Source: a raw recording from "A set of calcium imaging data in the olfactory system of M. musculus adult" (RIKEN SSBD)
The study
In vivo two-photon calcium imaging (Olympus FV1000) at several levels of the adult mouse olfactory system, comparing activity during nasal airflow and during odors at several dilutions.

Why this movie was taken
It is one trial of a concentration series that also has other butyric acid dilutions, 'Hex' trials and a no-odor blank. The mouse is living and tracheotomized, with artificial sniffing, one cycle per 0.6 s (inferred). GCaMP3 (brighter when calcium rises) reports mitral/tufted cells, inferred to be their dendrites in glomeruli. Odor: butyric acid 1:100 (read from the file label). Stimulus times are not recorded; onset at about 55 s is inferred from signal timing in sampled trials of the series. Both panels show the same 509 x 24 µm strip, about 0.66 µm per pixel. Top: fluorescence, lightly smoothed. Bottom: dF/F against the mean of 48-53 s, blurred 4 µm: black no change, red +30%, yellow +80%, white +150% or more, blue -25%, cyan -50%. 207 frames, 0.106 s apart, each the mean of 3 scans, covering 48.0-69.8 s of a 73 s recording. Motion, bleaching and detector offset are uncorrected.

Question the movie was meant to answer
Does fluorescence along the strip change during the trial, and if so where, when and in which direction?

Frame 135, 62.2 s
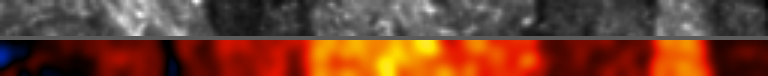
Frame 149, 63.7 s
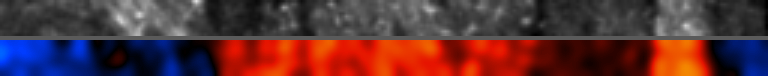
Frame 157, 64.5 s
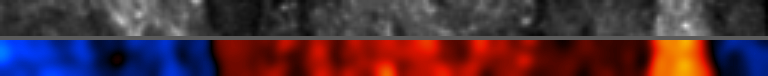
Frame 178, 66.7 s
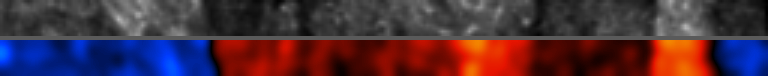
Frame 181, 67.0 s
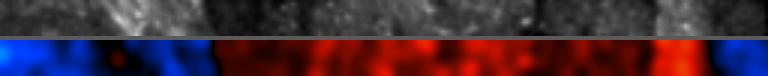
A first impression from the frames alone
Abrupt switch-off, long undershoot and loss of the resting sniff rhythm in the outer glomerulus. These tufts swing strongly with each sniff until 61.4 s, miss the next peak, reach baseline by 62.2 s and stay at about -14 to -23% until recovery begins after about 67 s. The resting cycle nearly disappears and later returns weakly. The middle territory and narrow band stay positive. Loss of the rhythm together with the mean suggests that ongoing airflow drive was lost or vetoed, not just that odor input ended. This would be an odor aftereffect on mechanosensory or spontaneous input, but terminal adaptation, lingering inhibition and spike after-hyperpolarization remain alternatives.

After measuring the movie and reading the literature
After odor, a glomerulus nearly stops following sniffs
After about six seconds of butyric acid, one strongly excited territory in one mouse drops below its resting brightness and nearly stops following the sniff rhythm for several seconds, in three of three butyric acid movies but in neither the no-odor movie nor a movie with a different odor; the cause is untested.

The cause is untested here: only mitral/tufted signals exist, from one mouse and one strip, with one trial per condition.

In this preparation artificial sniffing drives the tufts even without odor. The left territory swings 12.8 dF/F points with each 0.6 s sniff at rest. Butyric acid 1:100 raises it to +66% with a 39-point swing. At odor offset the 61.46 s peak is already small, the next is only a shoulder, and the trace goes below rest at about 62.3 s. It then sits near -19% with a swing of 3.0, so the rhythm is cut to about a quarter rather than abolished, and reaches 6.4 by the last 2.4 s. The observation is confirmed.

It is unlikely to be a processing or imaging fault. In 120 overlapping rest or blank windows the swing never fell below 0.85 of rest, against 0.21-0.33 after butyrate, and the grey panel gives the same ratios. All 28 tiles agree. Lateral shift is 0.4 um or less. Airflow has not stopped: core, middle and band keep the rhythm.

It repeats in 3 of 3 butyric movies (-18.6, -14.6, -15.1%) and not in the blank (-1.0%, swing 11.6). After Hex it is also absent. During Hex, however, the same territory is suppressed to -14% with swing 6.4 and recovers within about a second of offset. Its cycle troughs, -17.5%, nearly equal those after butyrate. I infer a near-silent floor that limits mean and rhythm alike, so their joint loss does not by itself show lost airflow drive.

Several measurements go against a simple adaptation account. Only 4 of 20 territory-trials excited above +40% undershoot, many others swing more than at rest, and 5 of 9 undershoots are in weakly excited territories. Rhythm recovers ahead of the mean in 2 of 3 butyric movies, not the third. Sensory-neuron adaptation (habituation after long odors is peripheral in PMC4585128) and lingering inhibition are about equally likely. The duration, more than 5 s against about 1 s after Hex, is the main point for adaptation.

Suppression of odor-excited mouse glomeruli after odor is already published (PMC13066794). What I did not find in print is the accompanying loss of sniff rhythm in one territory while neighbors keep it. The probable source paper was not readable, and its Fig 6/S6 may plot these trials. I score it as a new case of a known kind.

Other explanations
1. Lingering lateral or intraglomerular inhibition. For: neighbors stay active after odor; Hex shows a similar low-rhythm floor without exciting this territory; 5 of 9 undershoots occur in weakly driven territories. Against: Hex suppression ends within about 1 s of odor offset, with neighbors still above baseline. About 0.4.
2. After-hyperpolarization or intrinsic adaptation of mitral/tufted cells. For: this territory is strongly driven. Against: 16 of 20 excited territory-trials do not undershoot; more than 5 s is long. About 0.1.
3. Resting rhythm is residual ambient odor rather than airflow force, then adapted. Not excluded; overlaps with sensory adaptation.
4. Airflow stopped. Rejected: 1.67 Hz rhythm persists in core, middle and band. Under 0.02.
5. Focus, motion, bleaching or display. Against: left shift 0.4 um or less, opposite signs in neighbors, blank flat, same ratios in the grey panel. A small axial shift alone is not directly measurable. About 0.03.
6. Processing: averaging 3 scans attenuates a 1.67 Hz rhythm equally before and after odor (inference), and the fixed 48-53 s baseline cannot change swing ratios. Unsubtracted detector offset and blur make depth too small and allow some neighbor bleed. The excerpt ends at 69.8 s, so full recovery is unseen.

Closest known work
Nearest: PMC13066794 (opened, passages), iScience 2026, mouse mitral/tufted glomerular dendrites, two-photon GCaMP6f, 5 s odors. Same: odor-excited glomeruli are suppressed, persistently, after odor; glomeruli suppressed during odor rebound; adaptation and inhibition are discussed. Differs: no sniff-locked amplitude in the passages found, no artificial sniffing, concentration dependence stated as untested. Left as new: the accompanying reduction of the sniff rhythm in one territory while neighbors keep it. It cites Patterson et al. 2013 (odor afterimage; not opened).
PMC4585128 (opened, passages): 30 s odor habituates glomerular odor responses by sensory adaptation; differs in testing later odor responses, not resting or airflow activity.
PMC13116878 (opened, passages): resting glomerular activity partly driven by airflow-evoked sensory firing; no seconds-scale undershoot in passages read.
PMC7378796 (opened, passages): sniff-locking of sensory terminals and mitral/tufted cells, citing Connelly et al. 2015 on receptor-dependent mechanosensitivity. PMC4299258 (Connelly) could not be opened.

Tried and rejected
- Global airflow loss: rejected.
- Drift, duplicates, saturation as cause: rejected.
- Rule "strongly excited glomeruli undershoot": rejected, 4 of 20.
- Rhythm returns before the mean: holds in 2 of 3 butyric movies only (excess recovery 0.13, CI 0.09-0.16; 0.28, CI 0.21-0.36; but -0.01, CI -0.04 to 0.03 at 1:2700; tile bootstrap within single trials). Dropped as a general claim.
- Depth scaling with dilution: not seen beyond 1:100 being slightly deeper, one trial each.
- Loss of rhythm as evidence independent of loss of mean: weakened by the shared floor.
- My first draft gave 0.22 um per pixel; the decoded pixel is 0.66 um.
- 10 literature searches found no report of post-odor loss of sniff-locking in one glomerulus.

